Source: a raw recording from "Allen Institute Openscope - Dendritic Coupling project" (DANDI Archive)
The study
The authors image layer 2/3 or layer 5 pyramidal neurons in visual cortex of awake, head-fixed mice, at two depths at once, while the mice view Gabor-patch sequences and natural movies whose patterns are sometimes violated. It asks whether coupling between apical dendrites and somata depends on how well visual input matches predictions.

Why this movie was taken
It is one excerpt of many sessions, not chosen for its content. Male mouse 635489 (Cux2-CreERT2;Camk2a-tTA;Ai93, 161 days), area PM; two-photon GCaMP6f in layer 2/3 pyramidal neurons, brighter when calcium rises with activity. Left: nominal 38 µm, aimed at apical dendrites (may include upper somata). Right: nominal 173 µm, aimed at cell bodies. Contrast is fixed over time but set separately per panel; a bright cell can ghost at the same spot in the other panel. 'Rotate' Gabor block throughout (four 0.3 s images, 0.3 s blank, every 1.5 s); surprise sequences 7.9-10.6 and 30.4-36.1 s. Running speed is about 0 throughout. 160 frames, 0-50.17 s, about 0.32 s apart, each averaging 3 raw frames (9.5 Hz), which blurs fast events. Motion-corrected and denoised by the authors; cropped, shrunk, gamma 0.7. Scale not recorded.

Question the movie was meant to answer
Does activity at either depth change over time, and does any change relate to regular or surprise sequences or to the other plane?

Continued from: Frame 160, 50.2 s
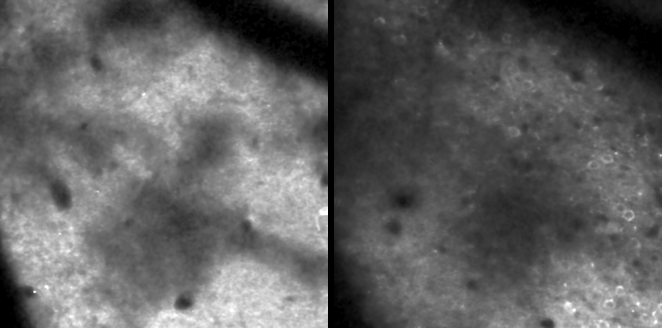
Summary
Layer 2/3 pyramidal neurons in PM fire sparsely. Spikes and dendritic events let calcium in, GCaMP6f reports it, and pumps and exchangers clear it, usually within about a second. In the deep plane, single somata took turns. The neuron or pair beside the small upper-right vessel peaked at 5.0 s and fired again at 13.9 and 37.9 s; an upper-left soma fired at 21.1-21.5 s. A lower-group soma was active at 0, 3.2, 9.2, 25.2-25.9, 28.4 (weakly) and 31.2-32.2 s. The isolated mid-plane soma peaked at 11.7 and 32.5-32.8 s. Beaded, dendrite-like processes lit up near 1.9, 13.9 and 25.6 s, and more weakly or partly at 7.3, 19.2 and 27.3 s, then stayed quiet. At least six deep sources were active together at 39.4 s. In the superficial plane, activity was mostly small points and short processes, including two distant groups at 30.6-30.9 s and a margin process at 45.8 s. The neuropil at both depths swung by several per cent, most strongly at 3.2 and 19.6-21.1 s.

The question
Activity clearly changes at both depths. It is related to the regular stimulus: neuropil at both depths carries a rhythm at the 1.5 s sequence period, about 1 per cent in amplitude and peaking late in each sequence. A link to surprise is not shown. The lower-group soma burst in both surprise blocks (9.2, 31.2-32.2 s) but also under regular stimulation (0, 3.2, 25.2 s), the mid-plane soma burst both outside and inside surprise, and the largest co-activation followed surprise by about 3 s. Two blocks are too few to test. Between depths, most bursts (5.0, 21.1 and 32.2 s) have no evident superficial match, and the brightening directly above the lower-group soma is what a ghost would give. Displaced partners are better evidence: a superficial point several cell widths from the beaded processes brightened at every one of their events. Some local coupling or shared input is therefore likely; whether surprise alters it cannot be told.

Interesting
1. The beaded deep processes and the displaced superficial point rose together six times between 1.9 and 27.5 s (correlation 0.8, far above time-shifted controls), and matching positions were correlated again in a recording of this mouse one day earlier. They could be basal and apical parts of one neuron, or two cells sharing input. A weaker candidate is the superficial point that follows the lower-group soma. Confidence is high in the pairing, moderate in one neuron. Test: trace the cell in a volume stack and compare the pair's coupling in regular and surprise sequences over the session.

2. At least six deep sources fired together at 39.4 s while neighbouring somata stayed quiet. They could be an ensemble sharing input, or reflect a brief arousal change. The field-wide epileptiform events reported in 1 of 7 mice of this genotype (PMC5604087) fit poorly, because the superficial neuropil rose only about 2 per cent. Confidence is high in the co-activation, low in its cause. Test: look for recurrence of the same cells and align to pupil size.

3. Several superficial dendrites lit together at 30.6-30.9 s, within half a second of the second surprise block's start, with no clear deep partner. Nothing similar marked the first block. If the violating image is the fourth of each sequence, as in related work (PMC10860604), they preceded it. Confidence is high in the event, low in any link to surprise. Test: average these dendrites over all surprise onsets in the session.

